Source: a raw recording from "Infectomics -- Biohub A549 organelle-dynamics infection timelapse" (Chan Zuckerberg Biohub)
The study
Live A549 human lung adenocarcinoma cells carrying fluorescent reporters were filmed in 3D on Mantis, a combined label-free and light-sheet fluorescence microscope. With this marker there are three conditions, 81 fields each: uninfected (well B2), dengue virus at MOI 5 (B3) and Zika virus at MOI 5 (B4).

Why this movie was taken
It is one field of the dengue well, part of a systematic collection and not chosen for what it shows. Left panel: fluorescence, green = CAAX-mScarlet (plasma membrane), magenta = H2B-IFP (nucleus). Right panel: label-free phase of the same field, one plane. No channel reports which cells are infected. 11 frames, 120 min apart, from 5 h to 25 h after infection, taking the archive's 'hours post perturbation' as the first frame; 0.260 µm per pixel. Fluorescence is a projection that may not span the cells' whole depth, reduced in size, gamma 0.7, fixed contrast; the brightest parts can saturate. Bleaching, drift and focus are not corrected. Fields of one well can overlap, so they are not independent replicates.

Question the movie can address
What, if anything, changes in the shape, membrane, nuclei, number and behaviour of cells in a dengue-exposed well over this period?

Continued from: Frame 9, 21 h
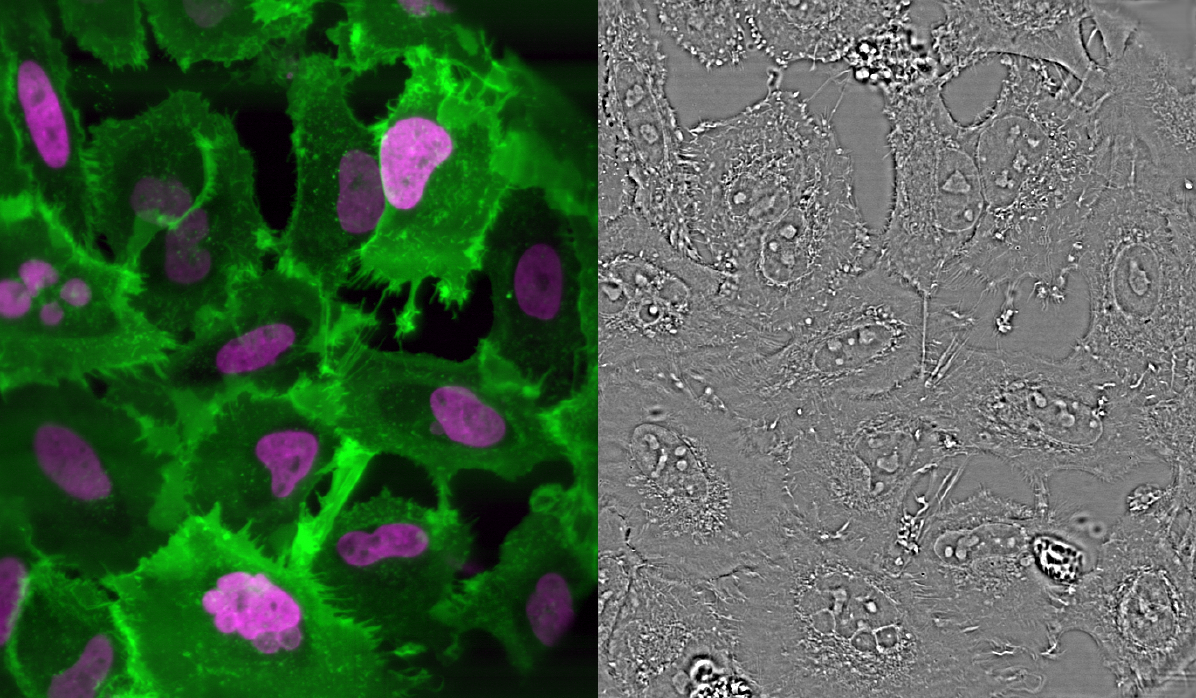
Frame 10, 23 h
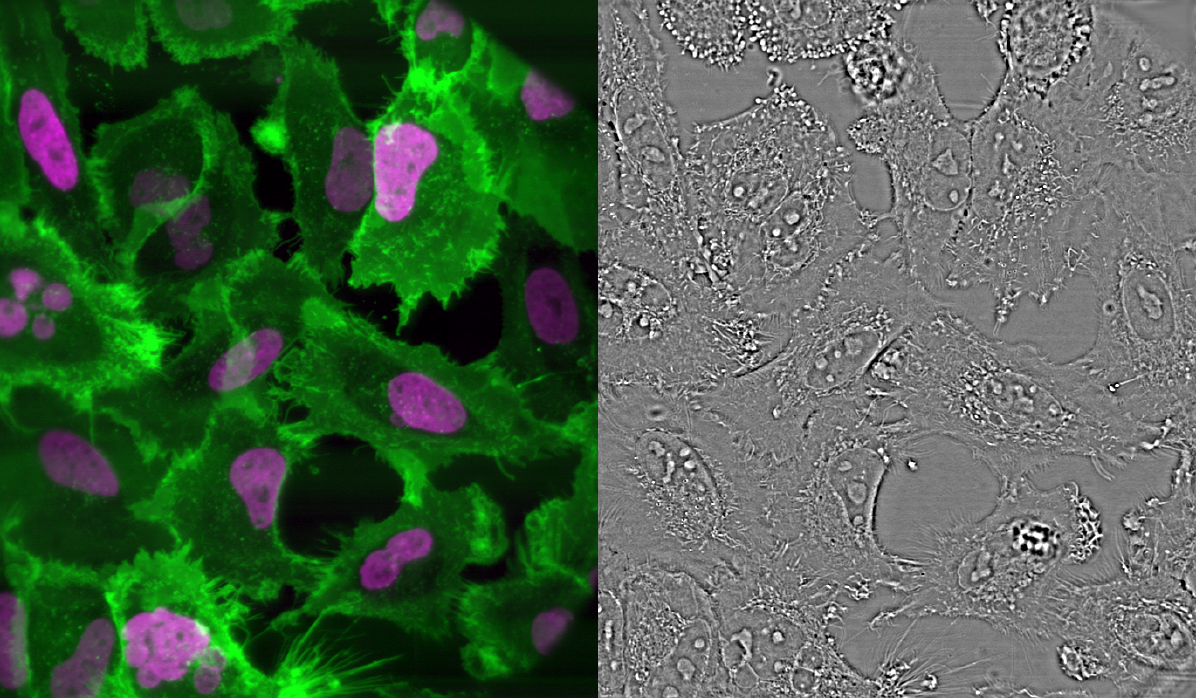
The cells are pulling harder against their contacts, and one strained connection has given way. The strap from the bottom cell is gone, and that cell has drawn back with its multilobed nucleus, leaving long retraction fibres on its trailing side. Where the strap had been, the gap has opened into a smooth, rounded hole, whose rim is probably held by contractile actin in the surviving neighbours. The tapered nucleus now lies along this rim, which supports local tension shaping it.

The waisted nucleus has narrowed to two lobes joined by a thin bridge. Its cell remains spread and the chromatin is not condensed, so deformation is likelier than mitosis or apoptosis. CAAX-mScarlet overlies the oval nucleus again, consistent with recurring lamellar overlap.

A compact cell with strongly beaded margins has entered at the top. Beading is heavier on its neighbours there and is returning at the upper tip of the upper-left pair. Uninfected A549 cells in this experiment also bead when compact, so beading alone marks neither infection nor death; stress or poor spreading could explain it. The refractile clusters persist, but I see no new clear death and no dengue-specific effect.

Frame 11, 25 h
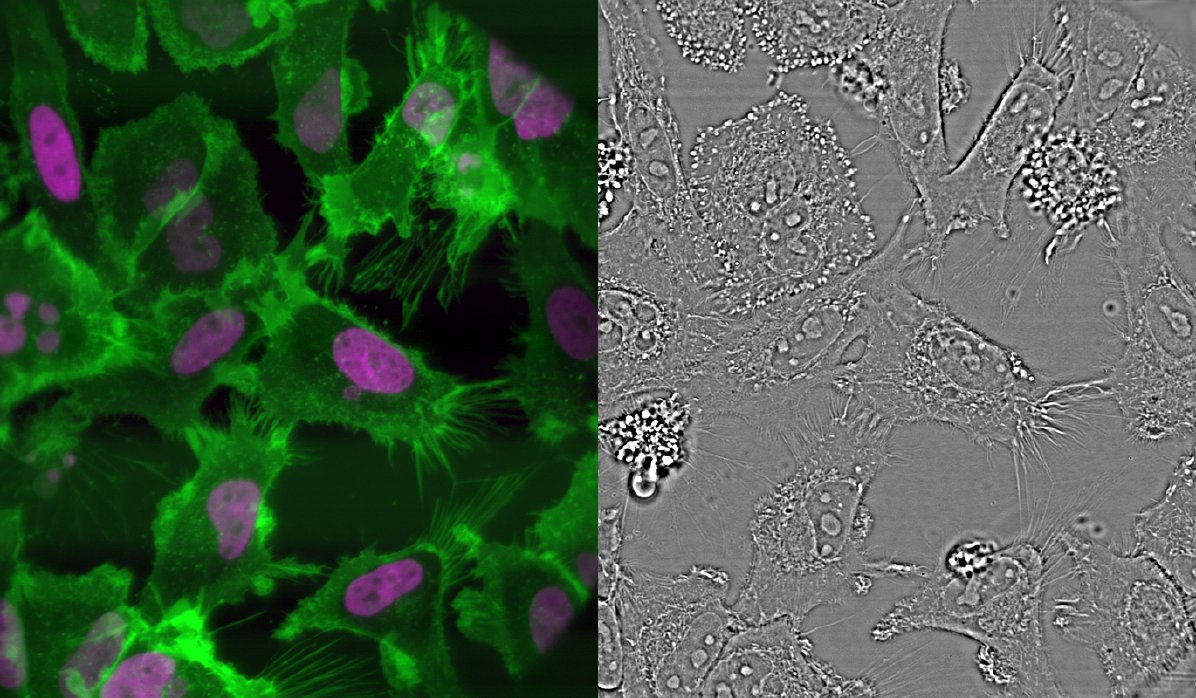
At least two previously spread cells have probably died within this interval, the strongest evidence of cell death so far. The cell with the brightest nucleus has collapsed into a mass of refractile blebs, leaving parallel retraction fibres where its sheet was anchored. Only small H2B-IFP bodies remain at the mass. At lower left, a flat cell is replaced by another blebbing cluster with faint nuclear fragments. Both fit apoptosis, in which contraction drives blebbing and chromatin breaks up, though the steps fell between frames. Both nuclei looked intact at 23 h, so collapse took under two hours. A third blebbing mass lies at the left edge, its origin outside the view.

Losing these neighbours probably helped open the large gaps, where survivors now pull free on fans of fibres. The waisted nucleus has become oval again, confirming reversible deformation, and the multilobed left cell survives. Beading now rims the whole upper-left pair without death.

At 25 h three uninfected fields are confluent with no such blebbing masses, whereas two other fields of the dengue well each contain several. That associates the deaths with the dengue well, but each condition is one well and infected cells are unmarked, so no single death can be assigned to the virus.

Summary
A549 cells spread by actin-driven protrusion, hold substrate and neighbours through adhesions, and round up to divide while retraction fibres keep them anchored. From 5 to 13 h the population mainly migrated and divided. A probable mitotic cell at 5 h was replaced by two spread cells by 7 h. Two further divisions are inferred by 9 h, when another cell at the lower-left edge was in mitosis, and a clear prometaphase-like cell at 11 h had probably divided by 13 h. From 15 to 19 h the cells closed gaps and overlapped lamellae, with no mitotic figure seen. At 21 h one cell at the top was possibly lost, near a refractile cluster. By 23 h a membrane strap had given way and a smooth-rimmed hole had opened. By 25 h at least two cells that were spread at 23 h had probably died, leaving blebbing masses and small H2B-IFP bodies, and a third mass lay at the left edge. Large gaps opened, while the surviving cells stayed attached on fans of fibres.

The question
The movie answers partly. It shows migration and membrane remodelling throughout, division early (5–13 h), nuclear deformation that was often reversible, and probable deaths concentrated late (possibly 21 h, more convincingly 25 h). Cell cover rose from about two-thirds of the field to about 95% by 21 h, then fell to about 88%. Resolved nuclei rose from 9 to 18 by 13 h and then stayed at 15–18, though cells cross the field edge and touching nuclei merge in such counts. Three uninfected fields went from 9–13 to 24–29 resolved nuclei, became confluent, still held a mitotic cell in one field at 25 h and showed no comparable blebbing masses. Two other dengue-well fields showed blebbing masses too, one already at 5 h and another by 15 h, and one still had a mitotic cell at 19 h. Death and weaker late growth are therefore associated with the dengue well, but division is not abolished there. Causation is not shown: infected cells are unmarked, each condition is one well, and starting densities differ. The clearest frames are 11 h for mitosis and 25 h for death.

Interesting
1. The left cell's nucleus was already divided into compartments in phase at 5 h, when saturated H2B-IFP hid them; the bodies spread farther apart from 15 to 21 h, yet the cell survived to 25 h. Earlier missegregation or a long-standing multilobed nucleus could explain it. I am confident of the persistence, not the cause. Lamin and cGAS imaging, with faster filming, would test it.

2. The upper-left presumed sisters had a membrane boundary at 11 and 15 h, but by 25 h their nuclei lie close together within one apparent outline, crossed by a membrane fold. Overlap is likeliest; fusion or regressed cytokinesis is possible. Confidence is low. The full 3D stack and a cytoplasmic-mixing assay would separate these.

3. Marginal beads on that pair largely vanished at 17 h, began to return at 23 h and rimmed the pair by 25 h without death. Compact uninfected cells bead as well, so beads may report reversible changes in adhesion or cortical tension rather than infection. I am fairly sure of the reversibility, not the mechanism. Myosin inhibition with actin imaging, plus dengue NS3 staining, would test tension and infection.

